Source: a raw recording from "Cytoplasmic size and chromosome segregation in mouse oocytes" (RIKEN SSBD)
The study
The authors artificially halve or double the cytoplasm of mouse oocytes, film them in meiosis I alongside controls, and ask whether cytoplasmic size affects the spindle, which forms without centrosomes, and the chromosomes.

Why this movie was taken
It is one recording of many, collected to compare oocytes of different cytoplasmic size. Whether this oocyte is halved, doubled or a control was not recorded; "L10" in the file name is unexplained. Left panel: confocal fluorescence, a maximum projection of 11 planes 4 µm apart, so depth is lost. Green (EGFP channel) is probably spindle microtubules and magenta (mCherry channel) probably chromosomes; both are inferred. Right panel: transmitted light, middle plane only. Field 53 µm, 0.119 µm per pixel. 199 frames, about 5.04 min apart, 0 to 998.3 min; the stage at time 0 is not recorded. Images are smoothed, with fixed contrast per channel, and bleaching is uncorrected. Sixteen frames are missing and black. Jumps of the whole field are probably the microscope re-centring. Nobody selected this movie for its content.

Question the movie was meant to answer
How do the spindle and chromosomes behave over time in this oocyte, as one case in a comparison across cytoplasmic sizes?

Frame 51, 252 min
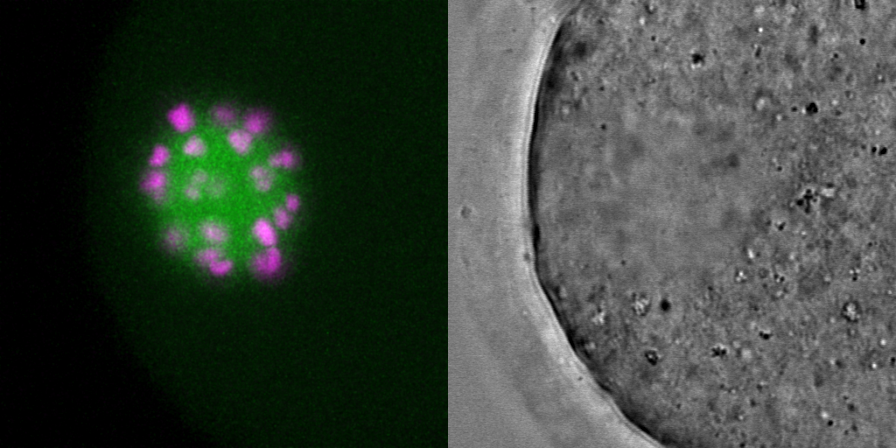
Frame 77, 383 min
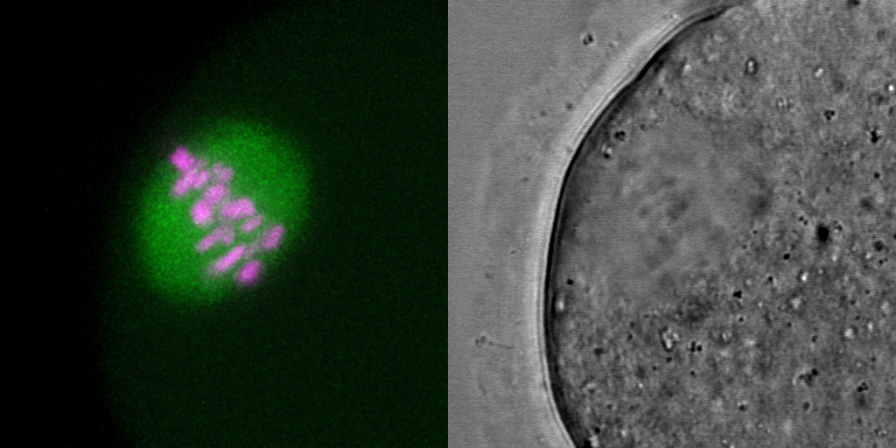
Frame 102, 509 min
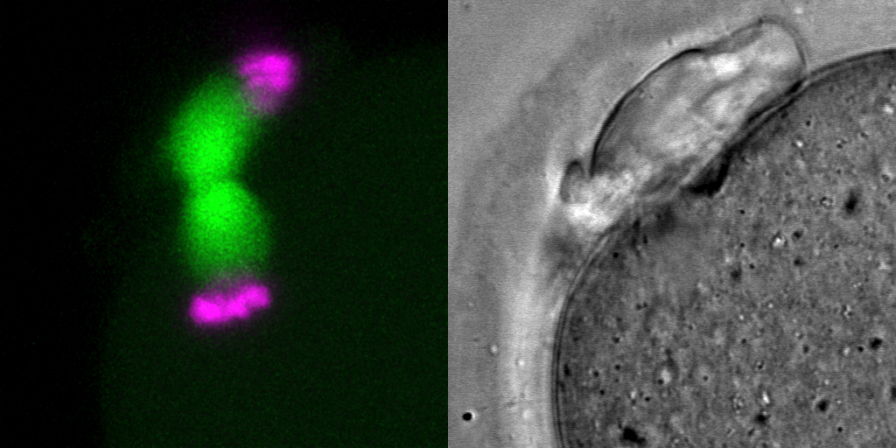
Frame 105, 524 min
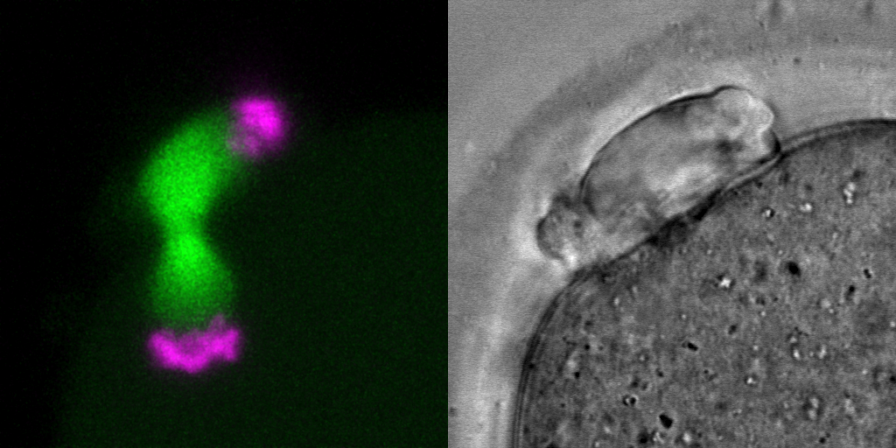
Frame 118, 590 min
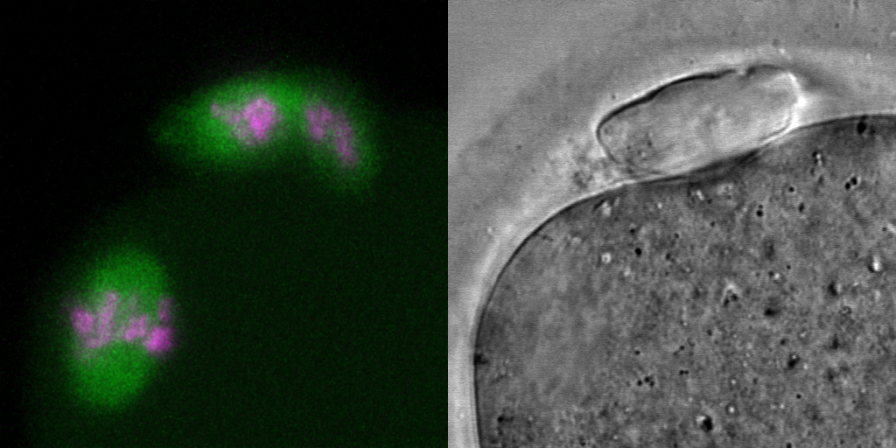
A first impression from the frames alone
A metaphase I plate forms, then loosens along the spindle axis, and anaphase starts from the loosened state. Seen: the bivalents form a fairly tight oblique plate at 363-368 min. By 398 min they occupy a block about 14 µm long. They tighten to about 10 µm at 439 min and are spread over nearly 15 µm of a 24-25 µm spindle at 464 min, the last view before two sets appear at 474 min. Established: some axial scatter and oscillation of bivalents is normal in mouse meiosis I, and the checkpoint there tolerates a few misaligned bivalents. Inference: stretched bivalents may lose central alignment through unequal poleward pulling or slow kinetochore-fibre remodelling, so anaphase began from a de-congressed set. Tilt toward the viewer is the main rival. A broad spindle foreshortens only weakly, so constant length alone does not exclude it. However, the spindle looks more slender at 454 min than at 368 min, whereas tilting should make it look rounder. Loosened alignment at anaphase bears directly on the cytoplasmic size question.

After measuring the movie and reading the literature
Egg chromosome plate seems to loosen; perhaps tilt
In one flattened movie of a dividing mouse egg, the chromosome row looks tight, then broad, tight and broad again before the chromosomes separate; the spindle tilting towards the viewer is the likelier main cause, but without the lost depth data a real loosening cannot be ruled out.

The test that would decide this, bivalent positions in 3D, cannot be run: the archive copy is a maximum projection, and projection alone can make a tilted plate look loose. Tilt as the cause here is inferred, not shown.

Seen. In this one mouse oocyte the bivalents form a narrow plate at frame 74 (8.3 µm along the spindle), fill 13-14 µm at 80-83, narrow to 9.35 at 88, and reach 14.2 at 93, the last visible frame before two sets appear at 95. The change survives other thresholds and axis angles. Frames 76, 79, 92 and 94 are black.

Other movies. Broadening above 12 µm occurs in 2 of 3 other oocytes and not in the one filmed on the same date. None of the 3 is as broad in its last visible frame: 9.9, 10.8 and 6.6 µm. A broad plate just before separation is therefore 1 of 4.

Why tilt is favoured. The spread reverses within minutes, and bivalents move in concert: in 8 of 8 frame pairs a shared axial scale beats shuffled positions, 2 of them marginally. Both anaphase sets at 95 look like discs viewed obliquely and later become thin. In the two other movies that broaden, the projected spindle shortens as the plate widens (rho -0.46 and -0.70). The reader's argument against tilt fails: narrowing of the spindle is a steady trend, unrelated to spread from frame 80 on.

What counts against tilt. In this movie length does not shorten with spread (rho -0.20). A circular tilted plate falls short of the observed extents; a plate 16 µm deep would fit at 50-56°, but its depth is assumed. The sets at 95 are deeper than tilt predicts (7.9-8.6 µm against 9.5-11.1). Fitted scales do not match the extents exactly. Single bivalents are not clearly foreshortened, and transmitted light and brightness do not help. Some real scatter or bivalent stretch is possible.

Literature. Published plate widths 30 min before anaphase are 10.7±1.9 µm in controls and 14.6±3.3 in extra-soft oocytes, measured only on spindles parallel to the image plane (PMC7125192). A later study uses 3D principal components, which removes tilt (PMC12457643). A weak checkpoint response to a few misaligned bivalents is known (PMC3898714). Of the source paper only the abstract was readable.

Verdict. The projected broadening is real. That anaphase began from a de-congressed plate is untested; mostly tilt is likelier (about 65%, against 20% for loosening as the main cause). The original 11-plane stacks would settle it.

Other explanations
A. True axial loosening as the main cause: about 20%. For: the six points above, especially the missing length change, missing foreshortening and extent beyond a circular tilted plate. Against: reversal within 10 min, disc-like anaphase sets, tilt-like rocking in 2 of 3 other movies; no depth data. B. Tilt plus about 1-2.5 µm of real scatter or bivalent stretch: inside the best explanation, not separable from a plate deeper than it is wide. C. Threshold, segmentation or axis error: under 5%, since the effect survives both changes. D. Re-centring or focus: re-centring shifts the whole field and cannot widen the plate along the spindle; focus effects are limited by the maximum projection (inference). E. One or a few off-plate bivalents driving the extent: contradicted, because the intensity-weighted axial SD also rises, 1.9 µm at 74 to 3.9 at 81, 2.3 at 88, 3.8 at 93.

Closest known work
PMC7125192 (opened), nearest: bounding-box width of the metaphase I plate 30 min before anaphase is 10.67±1.90 µm in control mouse oocytes and 14.61±3.25 in extra-soft ones; in its second experiment 21% of controls had misaligned chromosomes before anaphase. Same: late plate width in live mouse oocytes, values spanning those here. Different: only spindles parallel to the imaging plane were measured, and failure to align, not loosening after alignment, is described. Left as new, if real: tight-to-loose-to-tight-to-loose change before anaphase. PMC12457643 (opened): alignment measured by PCA of 3D chromosome positions, which avoids tilt; concerns Kif11 dosage. PMC3898714 (opened): states that meiosis I is unaffected by rare misaligned bivalents and that the checkpoint response to a few is weak; no plate dynamics. PMC3220673 (abstract only): a single bivalent inhibits polar body extrusion.

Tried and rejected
Bivalent foreshortening as a tilt measure: no significant relation between spread and axial autocorrelation width (rho -0.30, p=0.19), blob length (0.24, p=0.30) or blob aspect (-0.29, p=0.21); overlap confounds it and no positive control was run. Brightness along the axis as a depth cue: inconsistent sign (about -0.56 to 0.63); in anaphase sets at 96-104 the correlations have opposite signs in the two sets, which is not a simple tilt sign. Transmitted-light axial width: unrelated to fluorescence width (rho 0.12, p=0.60), noisy, wide at 81 and 93. Circular-disc model: fails at 80-83 and 90-93 for an 8-9 µm plate; the 16 µm-deep plate fits, but that depth is assumed. An L39 correlation of -0.83 used frames 66-90, a window I chose; the fixed pre-anaphase window gives -0.46, which is the value relied on.

